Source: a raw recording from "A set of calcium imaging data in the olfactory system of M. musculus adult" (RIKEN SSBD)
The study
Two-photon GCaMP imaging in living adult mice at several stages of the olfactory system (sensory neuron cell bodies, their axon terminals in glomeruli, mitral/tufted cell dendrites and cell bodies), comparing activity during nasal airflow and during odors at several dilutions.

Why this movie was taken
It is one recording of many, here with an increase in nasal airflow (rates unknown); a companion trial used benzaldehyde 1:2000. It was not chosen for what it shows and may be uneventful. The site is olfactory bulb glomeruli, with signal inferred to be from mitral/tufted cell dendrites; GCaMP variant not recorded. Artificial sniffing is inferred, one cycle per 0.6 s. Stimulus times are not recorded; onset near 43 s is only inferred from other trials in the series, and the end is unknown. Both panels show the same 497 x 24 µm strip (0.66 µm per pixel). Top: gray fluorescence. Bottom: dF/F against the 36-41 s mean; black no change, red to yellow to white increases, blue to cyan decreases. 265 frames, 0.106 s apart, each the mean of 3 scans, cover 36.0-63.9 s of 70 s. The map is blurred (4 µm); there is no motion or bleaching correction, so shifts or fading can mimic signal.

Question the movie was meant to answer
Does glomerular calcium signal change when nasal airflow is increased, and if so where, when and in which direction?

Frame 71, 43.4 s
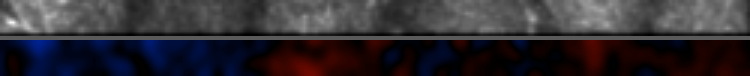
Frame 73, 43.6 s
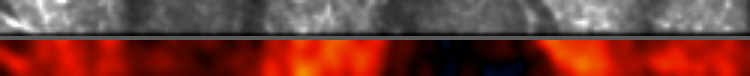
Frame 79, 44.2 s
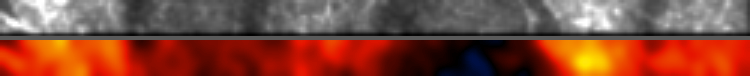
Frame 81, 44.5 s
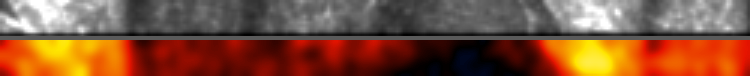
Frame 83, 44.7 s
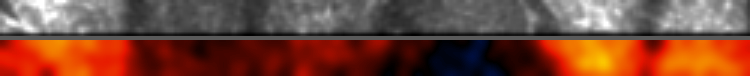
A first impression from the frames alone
The glomerulus that leads the response hardly beats at baseline, and adapts fastest. The third rises first (weak at 43.4 s, strong at 43.6 s), repeats its lead of about 0.2 s in the second wave, and is back near its mean by about 47 s. Before the stimulus it shows only a very weak 0.6 s beat. The second beats clearly at baseline yet gains only a weak response. So baseline sniff coupling does not predict size or order of the airflow response. Inference: the two may reflect different inputs, such as a low-threshold rhythmic drive and a high-threshold, rapidly adapting one, or a fast input soon cut by feedback inhibition.

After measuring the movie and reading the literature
Early, brief airflow response in one weakly beating glomerulus
In one recording, when nasal airflow rose, one smell-processing cluster that barely followed the sniff rhythm beforehand responded about a tenth of a second before three of its four responding neighbours and faded most completely, but one trial cannot show that it receives a separate kind of input.

What cannot be tested comes first: there is one airflow trial, no graded rates, no sensory-axon imaging and no drug, so the cause of the early response is open.

What is seen is that rising airflow excites five of six glomeruli, each with its own timing. The third, G3, is more than half way to its peak at frame 72, when G1 and G2 have barely begun. With noise resampled, it leads G1, G2 and G5 by 108-144 ms, but G6 by only 16-36 ms, which is not secure. In the next sniff G3 again precedes G2, G1 and G5, while G6 peaks before it.

G3 also loses its response most completely: 8% of peak remains at 47-49 s against 18-68% in the other four responders, and this survives correction for fading. Its decay constant is not shorter, however. It differs by lacking a second-sniff build-up and a lasting plateau.

Before the step G3 beats at 1.5%, against 8.1% in G1. Part of that small beat is shared with the unresponsive G4. The claim that baseline beat predicts neither size nor order does not hold as stated. For size, +0.43 over six glomeruli decides nothing. For order, weaker beat goes with earlier rise (+0.90 over five responders), a trend that five points cannot establish but that points against independence.

The companion benzaldehyde trial shows the same field. G3's per-sniff lead over G1 is similar there, but its lead over G2 vanishes and that over G5 falls by about half. A fixed sniff phase is thus supported against one of three neighbours. Odor-induced phase shifts, reported by papers citing the likely source, could explain the rest but were not tested. Under odor G3 remains active and follows each sniff, so its complete decay depends on the stimulus.

I favour ordinary glomerular diversity in latency and adaptation (about 55%), as already seen in glutamate input to these dendrites under odor (PMC8059884). Separate inputs (15%) gain something from the mismatch between G3's baseline and response phases; an unknown contaminant at the flow step (20%) remains possible.

Processing is unlikely to have made the effect. Averaging three scans gives 106 ms frames, so the lead is about one frame and finer values are interpolated; smoothing and gamma act on all glomeruli alike, and the lead is visible in unprocessed frame order. Missing offset subtraction alters percentages, not order. The excerpt omits the first 36 and last 6 s, so slower baseline changes are unseen. Axial movement cannot be checked in one plane. The claim covers one glomerulus in one trial.

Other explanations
1. Two separate inputs (low-threshold rhythmic, high-threshold adapting), the first reader's idea. For: G3's response phase differs from its baseline beat phase (lag to G1 near -315 ms at baseline, -183 to -224 ms during flow), and beat and size ranks differ for G2 and G3. Against: selected pair, n = 6, one trial; baseline beat partly common with G4; beat v latency +0.90 suggests a relation, not independence. About 15%.
2. Residual odor or contaminant puffed at the flow step. For: brief decay. Against benzaldehyde: airflow/odor peaks G2 31/226%, G3 54/74%, G4 about 5/50-58% early. Other contaminants not excluded; no air-purity record. About 20%.
3. Artefact of motion, focus, fading or averaging. Against: sharp borders, flat G4, neighbour-specific timing, shift at most 0.17 px. Fading in G1, G2, G5 (-16, -7.5, -13%) does not explain retention, which survives correction. Axial motion was not testable. About 5%.
4. Fast feedback inhibition on a fast input: one possible mechanism of the main explanation; untested (no drug, no input imaging). No separate probability; remaining 5% unassigned.

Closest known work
Nearest opened: PMC8059884 (passages): glutamate onto mitral/tufted dendrites with glomerulus-specific latency and adapting, facilitating or sustained responses that depend on odorant and concentration. Same: latency spread, stimulus-dependent adaptation. Differs: odors, not airflow steps. 
PMC12506969 (passages): cites Iwata 2017 for glomerulus-specific phases kept across flow rates. Differs: no step latency or adaptation in the passages read.
PMC13116878 (passages): heterogeneous airflow-dependent basal activity; slow signal.
PMC3027679 (passages): cells whose odor response changes with flow are not systematically those whose spontaneous activity changes; rat, electrophysiology.
PMC6597857 (passages): clean-air inhalation can excite or phasically suppress tufted cells.
PMC7378796 (passages): sniff-locking of input and output neurons.
Left as new: only the single example of an early, fully adapting airflow-step response in a weakly beating glomerulus.

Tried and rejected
Duplicate frames, saturation, in-plane motion as causes. Blur from a neighbour: G3 sub-parts agree. Time constant as proof of faster adaptation: fails. Fading as the cause of G3's low retention: fails. Benzaldehyde carry-over: pattern mismatch. My own earlier reading of a fixed sniff phase for G3: holds against G1 only, not G2 or G5. Sniff phase of G6: unreliable. Three searches for the likely source failed.

